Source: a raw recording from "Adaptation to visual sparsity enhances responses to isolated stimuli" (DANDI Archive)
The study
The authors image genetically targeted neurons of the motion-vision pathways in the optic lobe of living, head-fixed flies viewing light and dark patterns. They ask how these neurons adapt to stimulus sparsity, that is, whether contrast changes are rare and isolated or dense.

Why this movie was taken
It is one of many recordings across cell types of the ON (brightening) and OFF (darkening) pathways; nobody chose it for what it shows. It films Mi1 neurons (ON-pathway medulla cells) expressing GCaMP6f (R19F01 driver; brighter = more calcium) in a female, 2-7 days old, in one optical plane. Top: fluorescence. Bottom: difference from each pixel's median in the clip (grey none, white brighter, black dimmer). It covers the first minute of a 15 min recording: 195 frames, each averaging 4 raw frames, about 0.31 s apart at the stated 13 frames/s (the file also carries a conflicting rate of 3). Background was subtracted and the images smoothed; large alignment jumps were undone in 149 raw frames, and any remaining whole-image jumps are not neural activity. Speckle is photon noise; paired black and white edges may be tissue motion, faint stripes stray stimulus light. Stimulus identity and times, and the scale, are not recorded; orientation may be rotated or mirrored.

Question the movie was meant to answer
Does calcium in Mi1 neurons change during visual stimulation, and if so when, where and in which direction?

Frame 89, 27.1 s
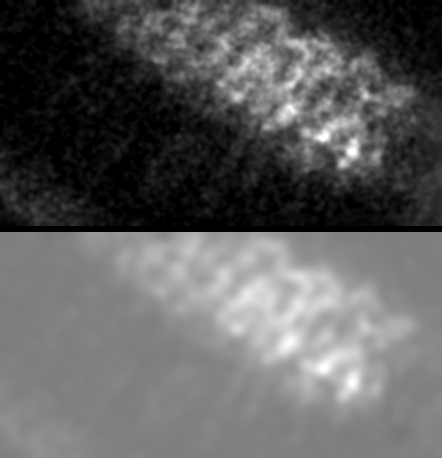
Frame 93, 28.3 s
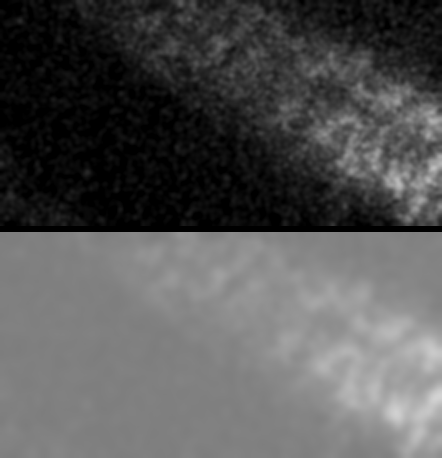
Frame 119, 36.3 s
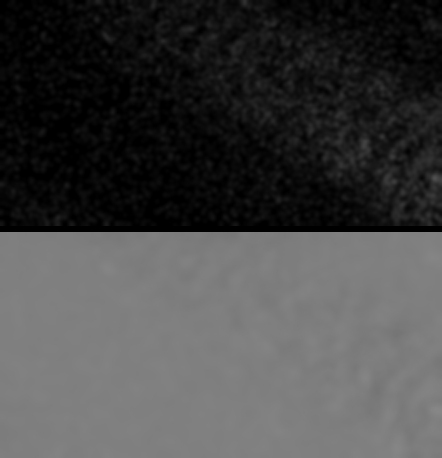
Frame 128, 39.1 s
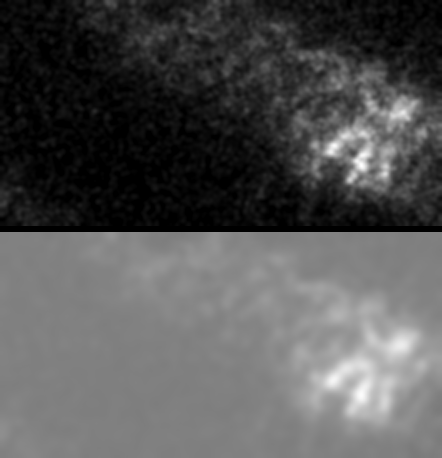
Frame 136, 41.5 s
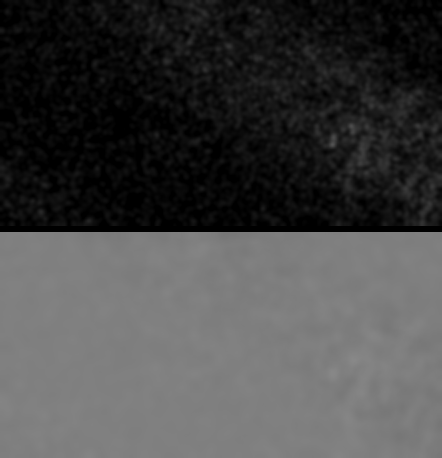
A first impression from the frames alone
The order of calcium along the Mi1 arc may reverse from one late response to the next. Seen: near 27 s the middle and dim end peak at 27.1-27.4 s and the brighter end at 27.7 s. Near 39 s the brighter end falls first. Near 47 s the dim end peaks first (46.8 s) and the brighter end keeps the last excess. Near 55.7 s the brighter end peaks and clears first. The order is therefore dim-first, brighter-first, dim-first, brighter-first, whereas all columns rise together in the seven light pulses. Established: Mi1 columns are retinotopic. Inference: bright edges sweeping in alternating directions would produce this, and fixed differences in clearance would not. Four events, the first disturbed by motion, could alternate by chance, and peak and decay order are mixed here.

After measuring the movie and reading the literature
Calcium order along fly visual columns reverses
In four of four late responses in one fly, calcium activity is centred earlier at one end of a row of visual columns and then, in the next response, earlier at the other end, most simply because an unrecorded pattern moved across the screen in changing directions; the cause itself could not be tested.

The test that would settle the cause, matching each response to the stimulus shown, cannot be run: the record holds no stimulus log, and the other 14 minutes were not available. What follows separates what is seen from what is inferred.

Seen. Mi1 neurons sit one per medulla column, and neighbouring columns view neighbouring points (established). In 4 of 4 late responses the centroid of calcium shifts smoothly along the row, with sign + - + - from dim to bright end: +0.54, -0.43, +0.27 and -0.35 s per 100 pixels at about 27, 39, 47 and 55 s. The same signs appear in both strips of the neuropil, in ten bins and without registration. All 7 light pulses show only a small lag of constant sign.

The order is not a clean sweep. Only the 27 s response is clearly ordered at onset (1.09 s). The other three are ordered mainly at offset, by -0.79, +0.47 and -0.76 s. At 55 s the columns peak together. The 27 s response also contains a tissue jump and a weak early rise in part of the brighter region, though the frames after the jump keep the sign.

Another fly gives support and a complication. L3 neurons, filmed for the same length, show seven dark-phase responses and then bands near 27, 41, 47 and 57 s, with onset lags of +0.50, -0.48, -1.05 and +0.87 s. Order reverses there too, on a schedule within about 2 s, which points to the screen rather than to this fly. But L3's signs run + - - +, so strict alternation does not repeat, and the relation between the flies is not constant as one axis of motion would predict. Two opposite pairs along different axes would fit both flies; that reading is post hoc. L3 pulses also have a fixed positive lag of 0.08-0.17 s. A second Mi1 fly is weak evidence: 6 of 8 events have signed onset lags, only 3 of 8 signed centroids. The other two movies opened do not test the claim.

Inferred. A pattern crossing the visual field in changing directions is the best explanation, about 80%. Local stimuli shown in sequence (10%), motion including movement in depth (4%) and spontaneous waves (3%) remain. Averaging, smoothing and background subtraction cannot flip an order, but a one-minute excerpt with four events cannot establish alternation as a rule.

The nearest paper opened, PMC13211874, uses flashes on Mi1 and moving edges on related cells without showing order along Mi1 columns in the passages read. The source paper could not be read. What is left is an ordinary example of retinotopy, useful for recovering a missing stimulus schedule.

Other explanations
1. Local stimuli shown one after another at different screen positions, not a continuous sweep: also gives ordered, reversible timing and cannot be told apart without the log. About 10%.
2. Tissue motion, including movement in depth: in-plane motion is argued against by registered, unregistered and per-strip results and by small L3 shifts (2 px or less on a half-size grid). Depth motion was not testable in one plane. About 4%; it may inflate the 27 s onset lag.
3. Spontaneous waves: disfavoured by similar schedules in two flies; about 3%.
4. Fixed clearance or indicator differences: the small fixed lag in 7 of 7 pulses cannot change sign; about 1%.
The remaining 2% is other causes. Within the main explanation, a light step followed by a dark edge at 39 and 55 s is possible and untested.
Chance: the signs are not noise, but strict alternation of four random signs occurs 1 time in 8, so alternation as a rule is not shown, and L3 breaks it.

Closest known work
Nearest opened: PMC13211874 (passages). Same: two-photon GCaMP6f in Mi1, full-field flashes, Mi1 receptive fields, statement of retinotopic lamina-to-medulla signalling, ON and OFF edges in eight directions for C2/C3, and T4/T5 ROIs chosen from edges in four directions. Differs: the passages read show no timing order along a row of Mi1 columns. What is left as new is only this example of the order reversing in four events; the principle (retinotopy) is established.
Others opened by passages: PMC10522332, T4/T5 ROIs separated by light versus dark edges; PMC8371135, flashes and receptive fields; PMC8967382, moving edges in lamina-pathway work; PMC10673857, Mi1 and L3 responses to expanding discs. None shows order along columns in the passages read.

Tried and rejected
Rejected as main cause: in-plane motion; amplitude dependence; fixed clearance. Could processing produce it? Averaging 4 raw frames blurs time by 0.31 s equally everywhere and cannot flip an order; the main lags (0.47-1.09 s) exceed one frame, but half-rise lags below 0.1 s are not resolved. Per-frame background subtraction removes one value from the whole frame, and smoothing mixes only neighbours. Saturation is at most 1.2% of pixels. If the conflicting 3 frames/s were true, all times would stretch, not the order. A single plane cannot exclude depth motion. Excerpting matters: one minute holds four events, so alternation could be a feature of the excerpt.
Not run: raw 13 Hz timing, the remaining 14 min, a spatial analysis of T4/T5 rec_16123816, registration of Mi1 rec_16123740. My first draft counted 7 of 8 signed events in that movie; the supported count is 6 of 8 at onset and 3 of 8 by centroid. It also called the L3 times nearly the same; two of four differ by about 2 s. Three guessed PMC ids failed or were the wrong paper.

